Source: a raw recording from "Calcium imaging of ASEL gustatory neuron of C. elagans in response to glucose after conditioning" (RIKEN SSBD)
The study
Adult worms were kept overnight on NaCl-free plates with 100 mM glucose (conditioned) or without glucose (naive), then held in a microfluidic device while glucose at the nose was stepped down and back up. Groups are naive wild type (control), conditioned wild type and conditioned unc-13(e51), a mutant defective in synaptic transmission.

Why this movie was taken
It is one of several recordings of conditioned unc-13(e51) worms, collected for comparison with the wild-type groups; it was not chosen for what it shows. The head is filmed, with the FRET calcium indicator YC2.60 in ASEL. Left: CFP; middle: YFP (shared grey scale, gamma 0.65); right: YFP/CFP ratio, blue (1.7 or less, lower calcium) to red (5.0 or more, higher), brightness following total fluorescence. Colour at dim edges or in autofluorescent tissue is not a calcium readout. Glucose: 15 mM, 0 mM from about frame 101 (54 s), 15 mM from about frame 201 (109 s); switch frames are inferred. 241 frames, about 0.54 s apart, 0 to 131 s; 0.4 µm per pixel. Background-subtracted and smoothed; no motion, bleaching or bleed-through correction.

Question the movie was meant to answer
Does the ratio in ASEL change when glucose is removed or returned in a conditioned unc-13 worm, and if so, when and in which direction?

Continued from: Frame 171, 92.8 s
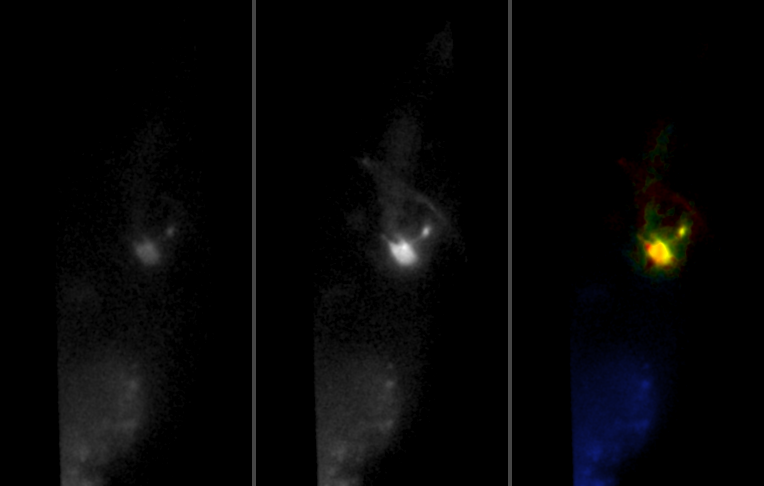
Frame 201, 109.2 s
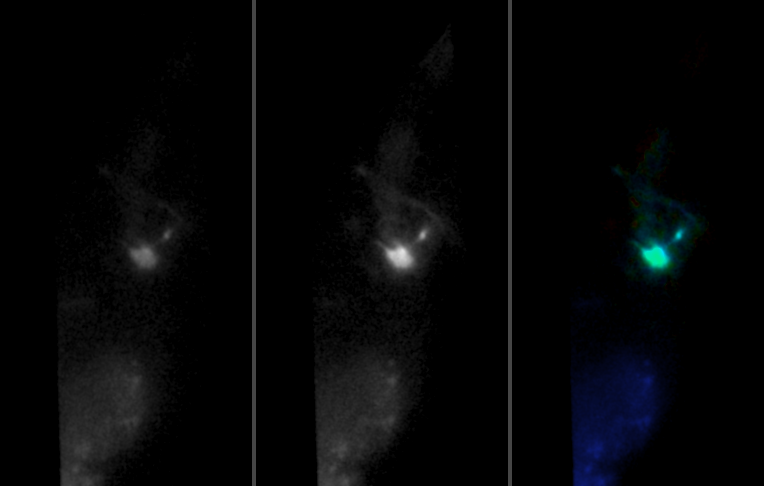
ASEL's calcium response collapses before glucose is thought to return, so this fall cannot simply be credited to that switch. The soma's YC2.60 ratio eases slightly by 95.5 s and holds near 4.1, with small fluctuations, through 103.7 s. It starts down at 104.3 s, reaches about mid-scale by 106.4 s and about 2.8 by 109.2 s, much faster than the earlier drift. The inferred return is at about 109 s, so most of the drop comes first. CFP brightens by about a third while YFP dims by a tenth, and the tissue behind is unchanged; this fits loss of FRET as calcium leaves the sensor, not bleaching, and the head is still.

The swelling falls together with the soma. ASEL has probably repolarized, closing voltage-gated channels so that pumps and exchangers win. Delayed adaptation or a spontaneous end to the depolarized state could do this without glucose. Alternatively, glucose arrived about 5 s earlier than inferred. That is less likely, because in two other conditioned unc-13 worms on the same schedule the fall starts only a second or two after the inferred return, while one conditioned wild-type worm's response also ended many seconds early; but this movie alone cannot rule it out.

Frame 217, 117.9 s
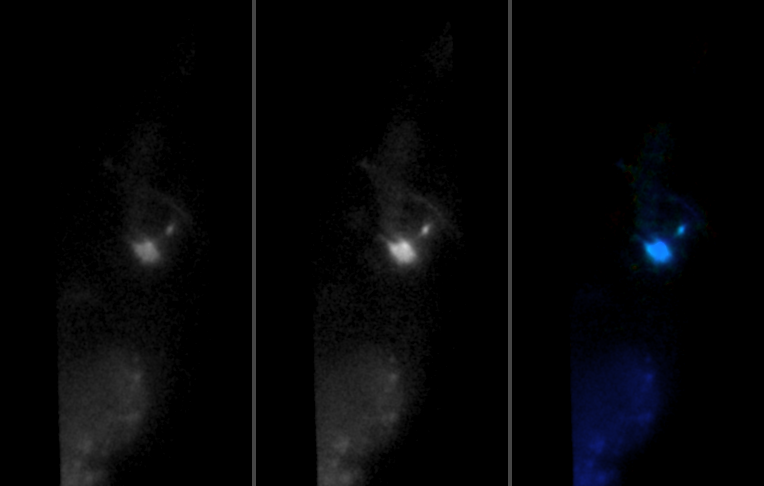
ASEL's calcium keeps falling after the inferred return of glucose, but more slowly than during the collapse, with no fresh step to mark the switch. The soma's YC2.60 ratio passes from about 2.8 at 109.2 s to 2.4 by 113.5 s, then eases to about 2.1, toward the bottom of the scale, by 117.9 s. Collapse and tail together follow one smooth decay with a time constant of about 6 s. CFP brightens by about a fifth while YFP dims by about a tenth, so the sensor is still losing FRET, and the tissue behind keeps its ratio. The slight forward head shift comes only at the end.

This decelerating decline fits a repolarized cell in which voltage-gated entry stays low while pumps and exchangers clear the remaining calcium; slow unbinding from the sensor and some YFP bleaching could lengthen the tail. Returned glucose clearly does not excite ASEL here. Glucose may be keeping it quiet, but the earlier onset still prevents crediting the switch. The swelling falls in parallel, at or slightly above the soma's level, so both compartments seem to clear calcium at a similar pace.

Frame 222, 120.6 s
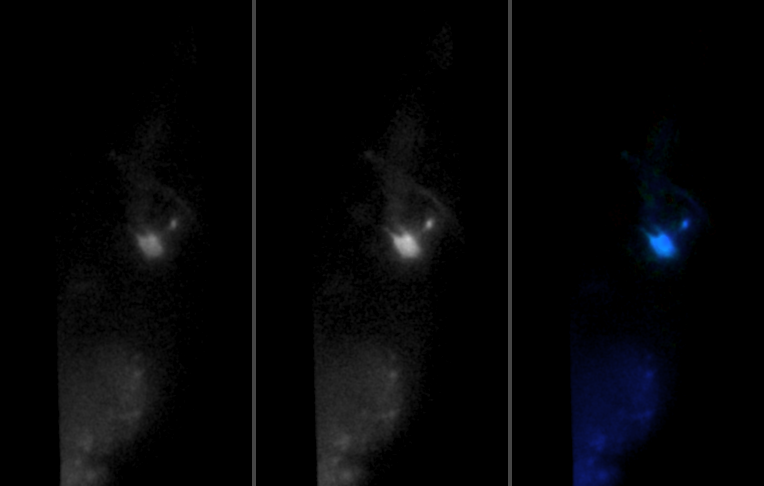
ASEL's calcium nearly levels off at a low level, about 11 s after the inferred return of glucose. The soma's YC2.60 ratio is at most slightly lower by 119.5 s than at 117.9 s and then holds, so the tail of the decline is almost spent. The swelling on its process slips a little more from about 119.5 s, ending at or just below the soma. Voltage-gated calcium entry is probably low, with extrusion close to balancing what remains; YFP bleaching could still add to the small fall.

The worm edges its head toward the nose while the tissue behind stays almost in place, and the soma looks more elongated and the swelling dimmer. A slight head extension or roll could cause this, so the swelling's small drop is not firm evidence of separate calcium clearance. ASEL shows no rebound with glucose present. That fits glucose keeping it quiet, but equally a response that had already ended.

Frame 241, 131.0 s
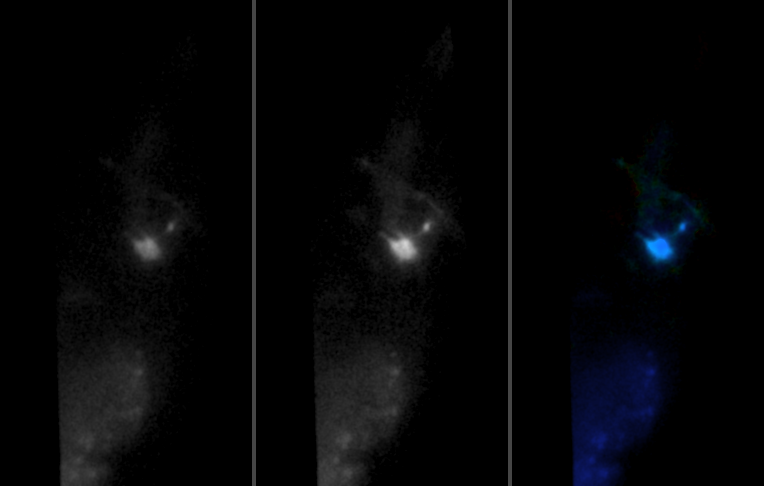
ASEL's calcium stays low to the end of the record, about 22 s after the inferred return of glucose. The soma's YC2.60 ratio is marginally lower at 122.3 to 123.9 s and back by 125.5 to 131.0 s, a change near the flicker. The swelling on its process stays at about the soma's level, and the slight backward head shift leaves both readings almost unchanged. Voltage-gated entry is probably minimal and balanced by extrusion, with the cell repolarized; the levelling also argues against rapid ongoing bleaching.

In this conditioned unc-13 worm, then, ASEL's calcium rose strongly within about a second of the inferred glucose removal, relaxed to a raised plateau, and collapsed starting about 5 s before the inferred return. Glucose probably suppresses ASEL through sensing that needs little UNC-13, but here the response may have ended by itself, and the fall's link to glucose depends on the true switch time. One worm cannot show what conditioning or the mutation changed.

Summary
ASEL is a taste neuron whose depolarization lets calcium in through voltage-gated channels, while pumps and exchangers remove it; YC2.60 reports the balance as YFP/CFP. In 15 mM glucose, ASEL's ratio fell from about 3.2 at 0 s to 2.7 by 5.5 s, partly recovered to 2.9 by 8 s, then declined unevenly to about 2.3 by 54 s. By 55.1 s, about a second after inferred glucose removal, it had jumped to 3.2, and it peaked at about 4.9 at 60 to 62 s. CFP dimmed while YFP held or brightened, so calcium almost certainly rose. ASEL then relaxed partway to about 4.4 by 71 s, held there until 86 s, and stayed above 4 until about 104 s, probably because it remained partly depolarized. Calcium collapsed from 104.3 s, reaching 2.8 at 109.2 s, mostly before the inferred glucose return, and levelled off near 2.0 by about 120 s, remaining so to 131 s. The swelling on its process followed the soma, with no lead that the frames resolve.

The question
The movie answers this partly. For removal, the answer is fairly clear: ASEL's ratio rises, from 2.3 at 54.0 s to 3.2 at 55.1 s and about 4.9 by 60 to 62 s, far above the earlier swings. Three other conditioned unc-13 worms and a naive wild-type worm also rise within a few seconds of the inferred removal, which supports the switch time. For return, it is uncertain: the ratio falls, but the fall starts about 5 s before the inferred switch and then runs on as one smooth decay (time constant about 6 s) with no fresh step. Either glucose arrived early or the response ended by itself; the second is likelier, since two other unc-13 worms start falling only a second or two after the same inferred time. The rise shows that normal UNC-13 function is not required for it, but this trial cannot separate glucose from flow or osmolarity, nor show any effect of conditioning or the mutation.

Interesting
1. ASEL's calcium swings over several seconds in constant glucose, notably the dip and partial rebound before 8 s. Its membrane potential may wander without normal synaptic input. Only moderately sure: the head slides back and forth in step with the early dip, the later swings are only about 0.1 in ratio, and the light could trigger them. Test: longer constant-glucose recordings at different light levels in better-held worms, and gap-junction or peptide-release (unc-31) mutants.

2. ASEL holds a raised plateau for over 30 s, then drops within seconds. It may have a depolarized state that ends abruptly; regenerative, all-or-none depolarization of ASEL by NaCl, dependent on the calcium channel EGL-19, is known (PMC6401061). Sure of the plateau, unsure why it ends. Test: mark the true switch with dye, vary the glucose-free period, record voltage, and repeat in egl-19 mutants.

3. ASEL ends slightly below its pre-removal level (about 2.1 against 2.3 to 2.4). Two of three other unc-13 worms also end below the level just before removal. This could be an after-hyperpolarization, increased clearance, glucose suppression or simply YFP bleaching. Low confidence. Test: no-switch controls under the same light, bleaching correction, and a calcium-insensitive sensor; osmotically matched sorbitol steps would test whether glucose itself matters.

